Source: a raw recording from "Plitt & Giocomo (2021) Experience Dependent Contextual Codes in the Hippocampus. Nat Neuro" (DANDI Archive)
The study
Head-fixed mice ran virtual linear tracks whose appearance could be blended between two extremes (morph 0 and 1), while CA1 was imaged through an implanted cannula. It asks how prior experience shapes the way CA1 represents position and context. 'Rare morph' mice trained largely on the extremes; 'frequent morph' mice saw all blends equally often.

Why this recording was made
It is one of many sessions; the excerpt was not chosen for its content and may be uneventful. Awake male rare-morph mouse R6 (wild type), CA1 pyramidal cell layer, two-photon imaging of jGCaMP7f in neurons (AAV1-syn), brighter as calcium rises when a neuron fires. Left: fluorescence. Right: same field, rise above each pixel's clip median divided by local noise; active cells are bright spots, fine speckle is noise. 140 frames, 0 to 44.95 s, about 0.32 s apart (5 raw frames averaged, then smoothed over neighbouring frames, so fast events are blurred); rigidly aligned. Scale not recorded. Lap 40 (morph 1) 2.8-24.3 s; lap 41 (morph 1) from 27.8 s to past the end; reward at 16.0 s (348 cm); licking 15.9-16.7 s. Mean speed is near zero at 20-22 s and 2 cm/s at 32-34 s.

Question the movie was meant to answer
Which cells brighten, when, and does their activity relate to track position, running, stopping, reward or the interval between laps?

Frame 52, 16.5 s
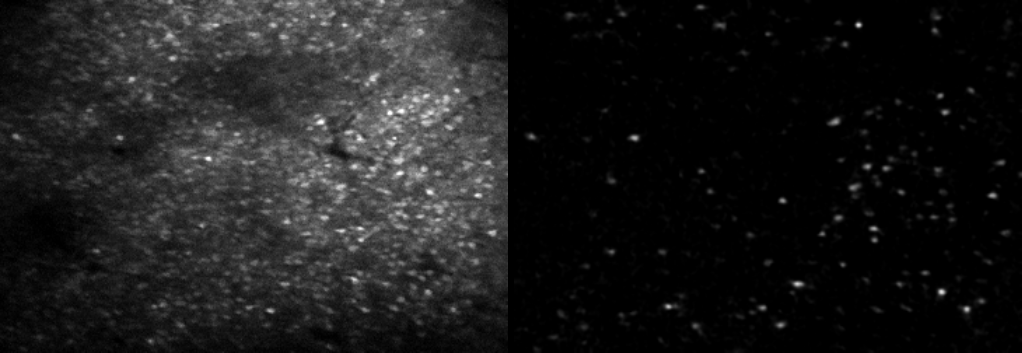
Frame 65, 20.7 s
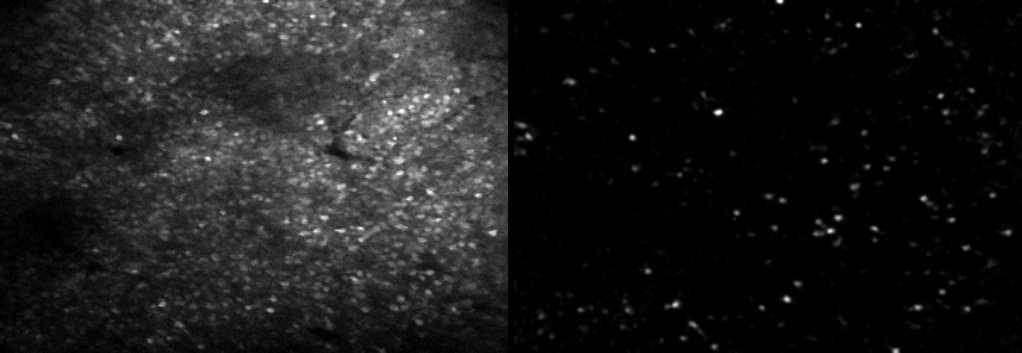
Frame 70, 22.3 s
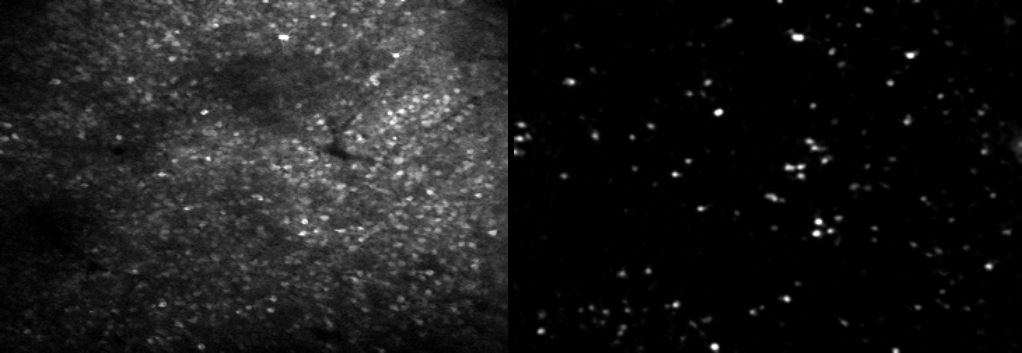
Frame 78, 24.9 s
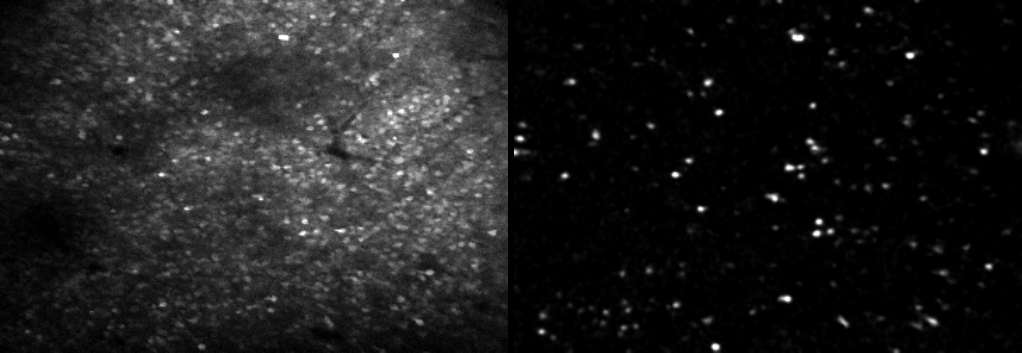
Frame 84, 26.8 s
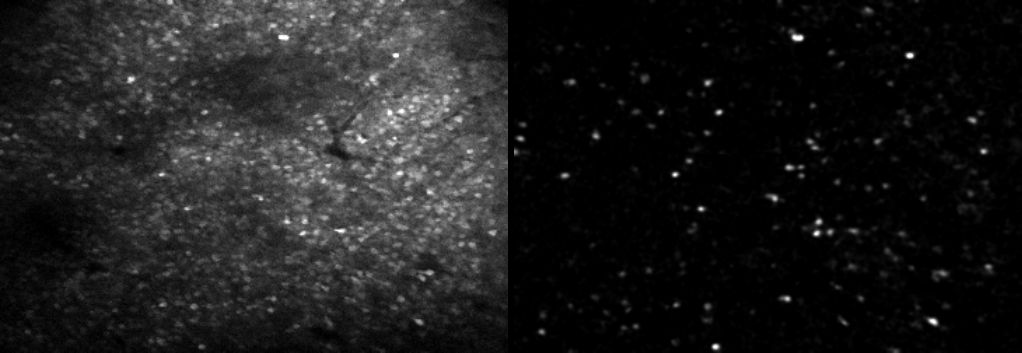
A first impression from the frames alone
At about the same track position, some reward-time cells fire in lap 40 but stay silent in lap 41, where no reward has been recorded. Seen: in lap 40 (16.5 s, about 350 cm, just after delivery) one cell of a touching pair and a second cell nearer the vessel are clearly active, and they strengthen to 17.8-19.1 s. In lap 41 at about 350-354 cm (44.6-45.0 s) neither is visible. The first cell's touching partner, which rose before reward in lap 40, is active again from about 42.4 s, and another cell of the same central group returns by 43.7 s. The notes left place and reward unseparated; this comparison splits the group into cells that recur with the approach and cells that do not. Inference: the non-recurring cells may need reward, licking or consumption instead of place alone. A slight position mismatch, different speed or ordinary lap-to-lap failure could also explain it, and only two laps are available.

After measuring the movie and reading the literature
Some reward-time hippocampal cells skip the next lap
Of 16 mouse hippocampal neurons that lit up as the mouse neared or received a reward on one virtual lap, only 3 lit up at the same place on the next lap, where no reward had yet been recorded, but this is one pair of laps and a role for reward is not shown.

First, what fails. The test this finding needs, the same cells on rewarded and unrewarded laps at matched speed, cannot be run: the clip has one reward and stops with the mouse at about 355 cm in lap 41. The nearest substitutes went against it or were weak. In rec_15970465, cells near 353 cm recurred on an unrewarded pass in 8 of 27, as elsewhere on that track (morph differed). In rec_15970497, reward-time cells did not return at moved rewards above an equal-window null; in rec_15970312 there was a slight excess.

The observation itself is confirmed. In lap 40, cells A (one of a touching pair) and C (nearer the vessel) brighten strongly around reward at 16.0 s. At the same places in lap 41 neither responds, while A's touching partner B and cell D are active again. Peaks are 20-37 baseline SD, and the last second of lap 41 shows no rise. B was bright while A was flat, so the pair is not confused.

The population shows the same in this lap pair. Of cells rising at 340-350 cm in lap 40, 3 of 16 recur, against 44 of 67 at 230-340 cm; up to 348 cm, where the end of the clip matters less, 0 of 7. The direction holds in 12 of 12 settings but is marginal in a wide window. Recurrence also dips elsewhere (1 of 5 at 250-290 cm), 3 of the 7 fired at other places in lap 41, and cells in one lap are not independent.

The cause is untested. Allowing for averaging and smoothing, 4 of 16 cells, three of them non-recurring, plus E, begin before any lick or reward. For these, consumption did not start the rise. The rest are undecided, and some are flat until reward. A, C and E do not rise at two other stops, so slowing alone does not explain them; some other cells of the group do rise at stops.

I put reward-proximity firing at 0.40 and ordinary lap-to-lap failure or shifting fields at 0.40, with lag or clip end 0.10 and speed 0.08. The excerpt could have produced the result by ending before the cells fired; averaging could not have produced A's silence.

The source paper could not be read. The kind of result is known: reward-relative CA1 cells fire more after rewards than omissions (PMC12229899, opened in part), place cells divide into space- and goal-referenced (PMC12229891), and fields near reward vanish when expectation falls (PMC9636178). Nothing new remains beyond one illustrative lap pair.

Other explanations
1. Ordinary lap-to-lap failure or shifting fields, about 0.40. For: 23 of 67 approach cells fail too; 3 of 7 reward-time cells fired elsewhere in lap 41; no repeat in rec_15970465. Against: 0/7 and 3/16 are lower than most neighbouring track.
2. Speed or deceleration, about 0.08. Speed was 9-12 cm/s in lap 40 against 13-17 in lap 41. For: (216,405) and (169,423) rise at the 32-34 s pause, and (120,458), (310,113), (312,238) at 20-22.5 s. Against: A, C and E do not.
3. Position lag or the clip ending too early, about 0.10. For: 9 of the 16 rises centre at 350 cm, which lap 41 reaches in its last second. Against: 0/7 up to 348 cm.
4. Bleed, drift or display scaling: about 0.02 for A-D.
Averaging and smoothing cannot create the silence of A in lap 41, but can move apparent onset earlier by up to about 0.65 s, which is why most onsets are left undecided. Excerpting could produce the result by hiding later firing in lap 41.

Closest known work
Nearest opened: PMC12229899 (Sosa, Plitt & Giocomo 2025, opened in part): CA1 reward-relative cells follow moved rewards and as a population fire more after rewards than omissions at warped-speed match. Same: CA1 two-photon, virtual track. Differs: many trials and true omissions; here one lap pair and no known omission.
PMC12229891 (Qian et al. 2025, opened in part): reliable place cells split into space-referenced (24.4%) and goal-referenced (30.7%). Differs: reward shift on a belt.
PMC9636178 (Krishnan et al. 2022, opened in part): fields near reward vanish and reliability falls (0.47 to 0.32) when expectation drops. Differs: sustained reward removal.
PMC7023678 (Gauthier & Tank 2018): not openable; known by title and citation.
Nothing new is left beyond one illustrative lap pair.

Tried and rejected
My earlier claim that reward-time cells follow moved rewards in other movies came from unequal windows; with equal windows it vanished in rec_15970497 and was weak in rec_15970312. My earlier claim that all these cells start before reward was too wide; 4 of 16 plus E pass the smoothing-safe test. A stricter 2-frame detector gave 7 reward-time events, 1 recurring. Co-activity in rec_15970566 (p=0.013) appeared for most other timing groups and was lost on detrending (p=0.14). Start-of-clip level as a sign of lap 39 firing held for A, not for the class.

